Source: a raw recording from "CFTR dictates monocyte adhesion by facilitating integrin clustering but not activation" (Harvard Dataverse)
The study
The authors ask how the chloride channel CFTR, mutated in cystic fibrosis, affects monocyte adhesion and integrins. Flow-chamber recordings were made on three days, with or without the chemokine CCL2 and with 0, 10 or 50 µM CFTR inhibitor.

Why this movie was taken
It is one of several short fields recorded for the adherence assay, to compare conditions; 'Adherence' names the assay, not what each cell does. Here CCL2 is present and monocytes were treated with 50 µM CFTR inhibitor (compound and timing not recorded). Monocyte source is not recorded. The paper describes a chamber coated with P-selectin and ICAM-1. Greyscale is transmitted light with DIC-like relief; nothing is fluorescently labelled, so integrins cannot be seen. Dark bands at top and bottom appear to be the channel walls. Flow runs right to left (inferred). Single panel, about 0.97 µm per pixel (inferred), 30 raw frames 0.1 s apart (rate inferred), 0 to 2.9 s, without registration or shading correction. Shear stress and time since flow began are unknown; nothing is recorded as added during the movie. Cell density differs between fields.

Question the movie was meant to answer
With CCL2 and 50 µM CFTR inhibitor, how do monocytes behave on the coated surface under flow, and how many, if any, stay in place?

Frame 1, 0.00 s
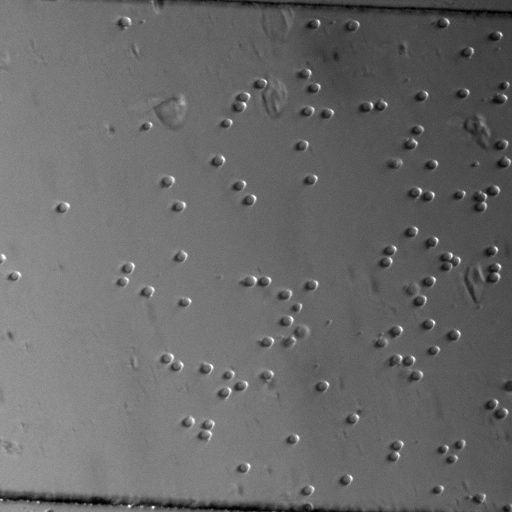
Monocytes are on or close to a surface that mimics inflamed vessel wall, and the question is whether they can hold on against flow. In such chambers, P-selectin on the coating binds PSGL-1 through short-lived bonds that slow cells into rolling. CCL2 then signals through its receptor CCR2, mainly, to switch integrins such as LFA-1 and Mac-1 to high affinity for ICAM-1, turning rolling into arrest. The experiment asks whether blocking CFTR alters that control; how a chloride channel would do so cannot be seen here, since nothing labels the integrins.

At this moment, roughly a hundred monocytes lie between the channel walls, more of them toward the upstream side and few far downstream. Most are round, about 12 µm across and sharply focused in one plane, which fits cells at the coated surface, and none is clearly flattened or polarised as a spreading or crawling monocyte would be. A few blurred bodies lie outside that plane; one frame cannot tell cells in passing fluid from material stuck in the chamber. Some cells lie in pairs or small groups, which could reflect chance, aggregates or cells captured beside others. Roundness suits both rolling and newly arrested cells, so one frame cannot separate rolling, firm adhesion and settling without bonds; displacement over the next frames will.

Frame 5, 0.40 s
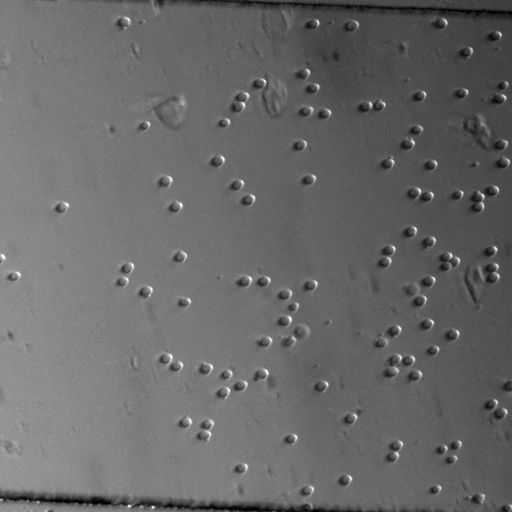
The monocytes' contact with the coating now shows up as motion: half of them creep downstream by 0.6 to 1.8 µm in 0.4 s, with a median near 1 µm, or about 2.5 µm/s. A few cover 3 µm, while others barely move. Slow, unequal movement among neighbours fits rolling, in which selectin bonds probably form at each cell's front and break at its rear, with bond number varying between cells. Cells that hold still may have arrested through integrins or paused between steps; 0.4 s is too short to tell.

Three monocytes start at about 30 µm/s and fall below about 10 µm/s by 0.4 s, and at least two sharpen as they do so, suggesting cells being captured, or caught again after a slip. Another settles less well: it comes down the flow line as a faint smear, appears beside a slow cell in the lower upstream cluster, and still travels at about 30 to 45 µm/s. So 50 µM inhibitor does not abolish initial surface interaction here. Several blurred bodies stay exactly fixed, so they are stuck in the chamber rather than carried in passing fluid.

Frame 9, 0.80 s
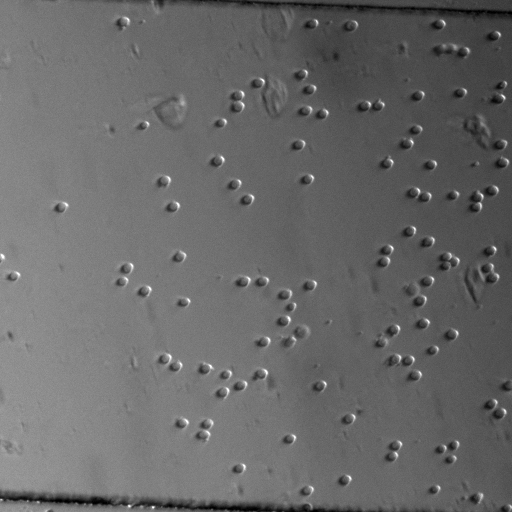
The monocytes keep rolling on short-lived bonds, and one shows how briefly such a bond can last. The cell that came out beside the lower upstream cluster slides on at about 30 µm/s, fades at 0.6 s with a faint trail running downstream of it, and is gone by 0.7 s, when the trail continues to the downstream edge of the field. It was swept back into the flow, probably when its last few tethers broke, so surface contact here does not guarantee stable capture. Another free monocyte crosses the upper part of the channel at 0.5 s as a faint streak, without slowing.

Most other cells stay engaged, advancing about 0.7 to 1.6 µm in 0.4 s, while a few cover 4 to 5 µm. One of these, just above that cluster, makes about 3 µm of its advance in 0.2 s around 0.6 s, as expected when a rear bond breaks before a new one takes the load; in rolling neutrophils, breaking one tether gives such a microjump (PMC4928115). In two close pairs, one cell advances 4 to 5 µm while its partner shifts less than 1 µm, so bond number or integrin state probably differs from cell to cell, as the flow on neighbours should be similar.

Blurred bodies appear beside a slow cell near the upper wall at the end of a faint trail from upstream, so they have just come in with the flow, as separate cells or an aggregate.

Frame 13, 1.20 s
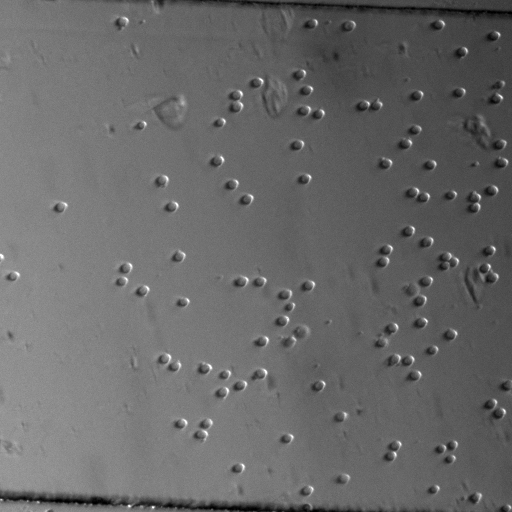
Rolling monocytes keep their hold on the coating, while a few more contacts fail. The blurred bodies beside the slow cell near the upper wall slide downstream at about 30 µm/s until 1.0 s, smear out at 1.1 s, and at 1.2 s leave only a streak running to the downstream edge, so they were carried off rather than captured. Their flow-aligned row suggests a loose string of cells or an aggregate, perhaps tethered weakly to the surface or to that cell, which stays behind.

In the lower middle of the channel, one monocyte creeps about 4 µm up to 1.0 s, then covers 7 to 8 µm by 1.2 s and softens in focus. A second, closer to the lower wall, had moved less than 2 µm in 1.1 s and also begins to slip and soften at 1.2 s. Both have probably lost load-bearing bonds; whether they detach or are caught again is still open. The second shows that very slow creep is no guarantee of a firm hold.

Most others advance about 0.7 to 1.6 µm, as before. Near the upstream edge, one of two touching cells moves about 3 µm while its partner shifts by 0.5 µm. Such nearly still cells are the arrest candidates, but none visibly spreads.

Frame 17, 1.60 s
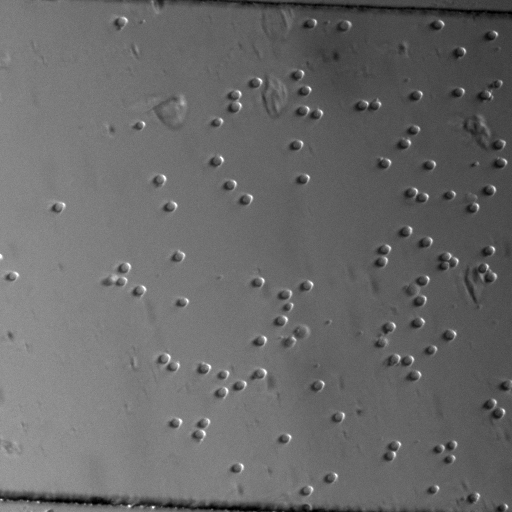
The monocytes now show that a failed bond has two outcomes, quick recapture close by or release into the flow. The first cell to slip in the lower middle of the channel stops within about 1 µm more and sharpens by 1.3 s. Its neighbour near the lower wall slips a further 11 µm by 1.4 s, then slows sharply and regains focus, so it too is caught again. A cell near the upstream edge does the same, smearing at 1.3 s, landing about 10 µm downstream by 1.4 s and then hardly moving. Fresh P-selectin tethers probably form as each cell skims the coating, though integrins could help.

Two others let go completely. Both had been rolling at about 5 µm/s, faster than most neighbours, which fits cells held by fewer bonds. One, mid-channel, fades at 1.5 s with a trail that runs about 125 µm to a slow pair on the same flow line, and at 1.6 s a blurred cell sits there, so it is almost certainly the same monocyte. In the upstream cluster, one of two touching cells leaves only a faint image at 1.6 s, with a trail downstream, while its partner holds. Most others creep 0.6 to 1.7 µm, so holding still remains weak evidence of integrin arrest.

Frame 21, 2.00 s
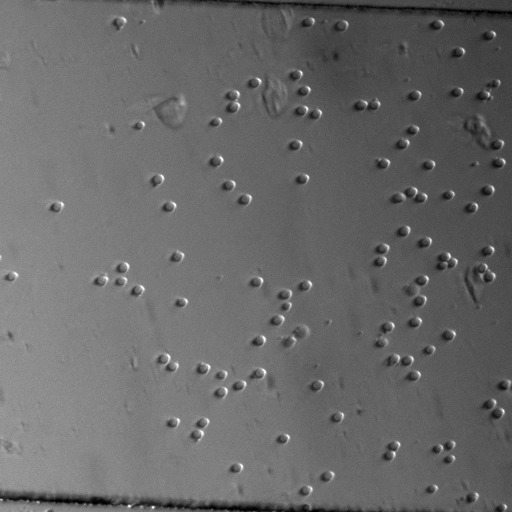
Monocytes that lost their grip are being caught again, beside cells already held. The blurred cell near the slow downstream pair was being captured: it advances about 5 µm by 1.7 s and sharpens, then slows to about 8 µm/s from 1.8 s.

The faint cell in the upstream cluster is gone by 1.7 s, just as a cell appears beside a close pair about 65 µm downstream on the same flow line, where the trail at 1.6 s had pointed. They are almost certainly the same cell, travelling at more than about 0.6 mm/s before new tethers stopped it. It slides at about 20 µm/s for 0.2 s, then moves ahead at about 40 µm/s, so its hold is weak. At 1.8 s free monocytes still pass through the lower part of the channel as long streaks without being caught.

In other leukocyte assays, held cells help capture passing ones through L-selectin and PSGL-1; flow shadowing or chance could also explain these landings. Most others still creep by 0.7 to 1.5 µm, the fastest by 3 to 4 µm, and none spreads.

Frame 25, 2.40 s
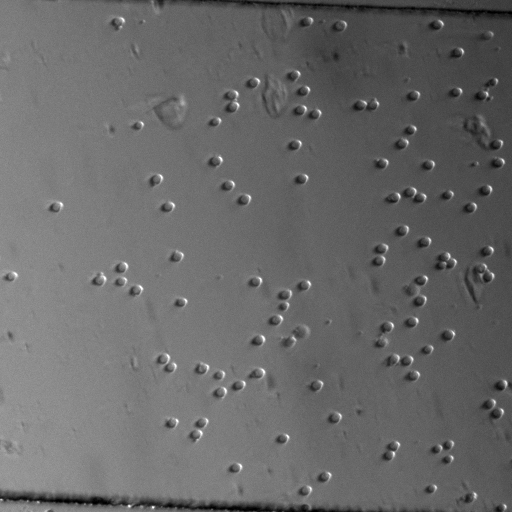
The monocytes' bonds mostly hold through this interval, and one weakly held cell strengthens its grip. The cell that had pulled ahead of the close pair travels about 4 µm, half of it in the first 0.1 s, then slows to about 5 to 8 µm/s and sharpens. It is settling toward the rolling range of its neighbours, probably as more P-selectin tethers share the load, so its poor hold was temporary.

One contact now fails: a monocyte near the upper wall at the upstream edge rolls about 1.3 µm up to 2.3 s, then fades and blurs at 2.4 s with a trail about 45 µm long, the pattern earlier releases showed. Over the preceding second it had rolled at about 5 µm/s, faster than most cells, so it too was probably held by few bonds. Whether it is recaught is open.

Most others creep 0.7 to 1.4 µm, and a few roll about 3 µm in small steps without a jump. About half, including members of tight groups, shift by 1 µm or less. These include any cells arrested by integrins despite the inhibitor, but such small shifts also fit slow rolling, and the absence of spreading keeps arrest unproven.

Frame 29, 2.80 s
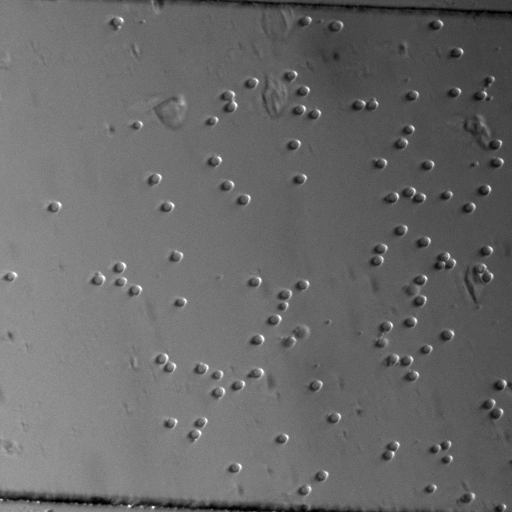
The monocytes' slow rolling continues, and the one open release ends in loss. The cell that let go near the upper wall at the upstream edge is gone from its place by 2.5 s and can be followed as a streak along its flow line, at about 1.4 mm/s and then 2 mm/s, until it leaves the downstream edge at 2.7 s. Its speeding up fits a cell lifting from the slow layer at the surface into faster fluid. It passes other held cells without being recaught.

No other clear release or capture appears. Most cells creep about 0.6 to 1.4 µm in 0.4 s, while a few, including one close to the upper wall and another in the upper middle of the channel, advance 3 to 4 µm in small steps. Such steady progress fits P-selectin bonds forming at the front about as fast as they break at the rear. About half the cells shift by 1 µm or less, and none visibly spreads.

So with 50 µM inhibitor and CCL2, most monocytes remain on the surface, but largely by slow rolling. Integrin arrest in the stillest cells, and any effect of CFTR, would need longer tracking and the untreated fields.

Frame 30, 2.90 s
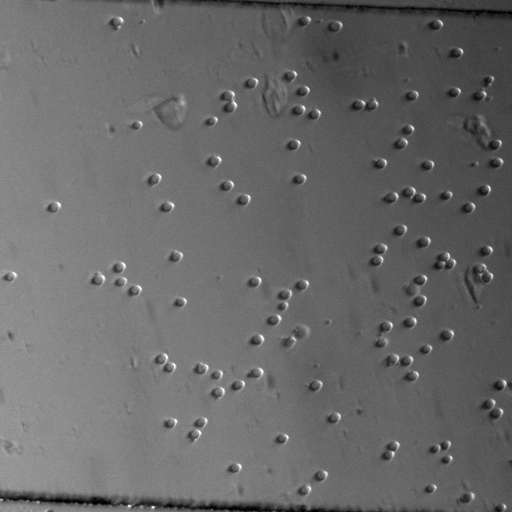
The monocytes stay engaged through this last 0.1 s: no cell visibly lets go, lands or jumps. The median cell edges downstream by only about 0.2 µm, and the fastest, including the one rolling close to the upper wall, by 0.7 to 0.8 µm, while the tight cluster of three farther toward mid-channel barely shifts. That fits continued rolling, with P-selectin bonds probably turning over at different rates in different cells, but 0.1 s is too short to tell a rolling cell's pause from integrin arrest.

Over the whole movie, then, most monocytes exposed to CCL2 and 50 µM inhibitor keep surface contact by slow rolling, with a few released and some recaught. Only two sharply focused cells hold within 1 µm throughout, without visible spreading. Most complete releases come from cells rolling faster than their neighbours, but one very slow cell also slipped, so even the stillest cannot be called firmly arrested from 2.9 s, and this field alone cannot show what CFTR contributes.

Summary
Monocytes in this chamber stay on the coated surface by balancing bond formation against bond rupture under flow. P-selectin binding to PSGL-1 probably supplies the short-lived tethers, and CCL2 should raise integrin affinity for ICAM-1, but no bond is directly visible. From 0 to 2.9 s, most of roughly a hundred cells remain at the surface and creep downstream, typically 5 to 14 µm and at most about 25 µm, a median of 3 µm/s, consistent with slow rolling. Free monocytes meanwhile cross the field as faint streaks at more than 1 mm/s. Early fast cells slow and sharpen by 0.4 s. Contacts also fail: one newcomer is swept away by 0.7 s and a short row of cells by 1.2 s, three rolling cells slip around 1.1 to 1.3 s and are caught again within about 8 to 14 µm, and three let go fully at 1.5, 1.6 and 2.4 s. Two of these are recaught beside held cells about 125 and 65 µm downstream; the third leaves the field at 2.7 s. The three full releases had been rolling at about 5 µm/s, faster than most. No cell visibly spreads or polarises.

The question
With CCL2 and 50 µM inhibitor, most monocytes keep contact but roll slowly; a few detach and some are recaptured. Only two sharp, round cells, one mid-channel and one in the upstream cluster, stay within 1 µm for all 2.9 s; about 15 more move only 3 to 5 µm. A few blurred or irregular fixed bodies cannot be counted confidently as monocytes. Single fields from the same day give context: with CCL2 and no inhibitor, or 10 µM, at least 95% of several hundred tracked cells stay below 0.5 µm/s, whereas two fields without CCL2 roll at a median of 2.7 µm/s, much as here. Another 50 µM field also mostly rolls, at about 2 µm/s. This fits loss of CCL2-triggered arrest at 50 µM, but cell density differs several-fold, perfusion times are unknown, and the inhibitor's specificity was not tested here. Other work finds that monocytes lacking CFTR activate integrins normally but cluster them poorly (PMC13685610); this movie cannot show either step.

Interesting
1. Passing or released monocytes repeatedly stop beside held cells: a newcomer at 0.1 s, the row at 0.8 s, and recaptured cells at 1.6 and 1.7 s all first stop 10 to 14 µm from a neighbour. A random point in the field falls that close only 13 to 21% of the time, up to 31% in the crowded upstream half. This could be secondary capture through L-selectin and PSGL-1, or flow disturbance or chance. Confidence is moderate that landings cluster, low for the cause. Test it by blocking L-selectin, lowering cell density, and comparing many landing sites with random positions.

2. A fixed mid-channel monocyte sits next to one that travels about 14 µm in 2.9 s. Such neighbours may differ in integrin activation, selectin-ligand number or local coating. The motion difference is certain, the cause is not. Test it with a reporter antibody for active integrin, integrin blockade, and imaging of the coating.

3. One upstream monocyte slows as it nears a fixed, elongated body, advancing about 6, 5 and 3 µm in successive 0.8 s intervals, then under 1 µm from 2.4 to 2.9 s. The body could be an adherent cell or remnant that offers ligands or disturbs flow. Confidence is low, from one cell. Test it by staining the body and tracking many passing cells.

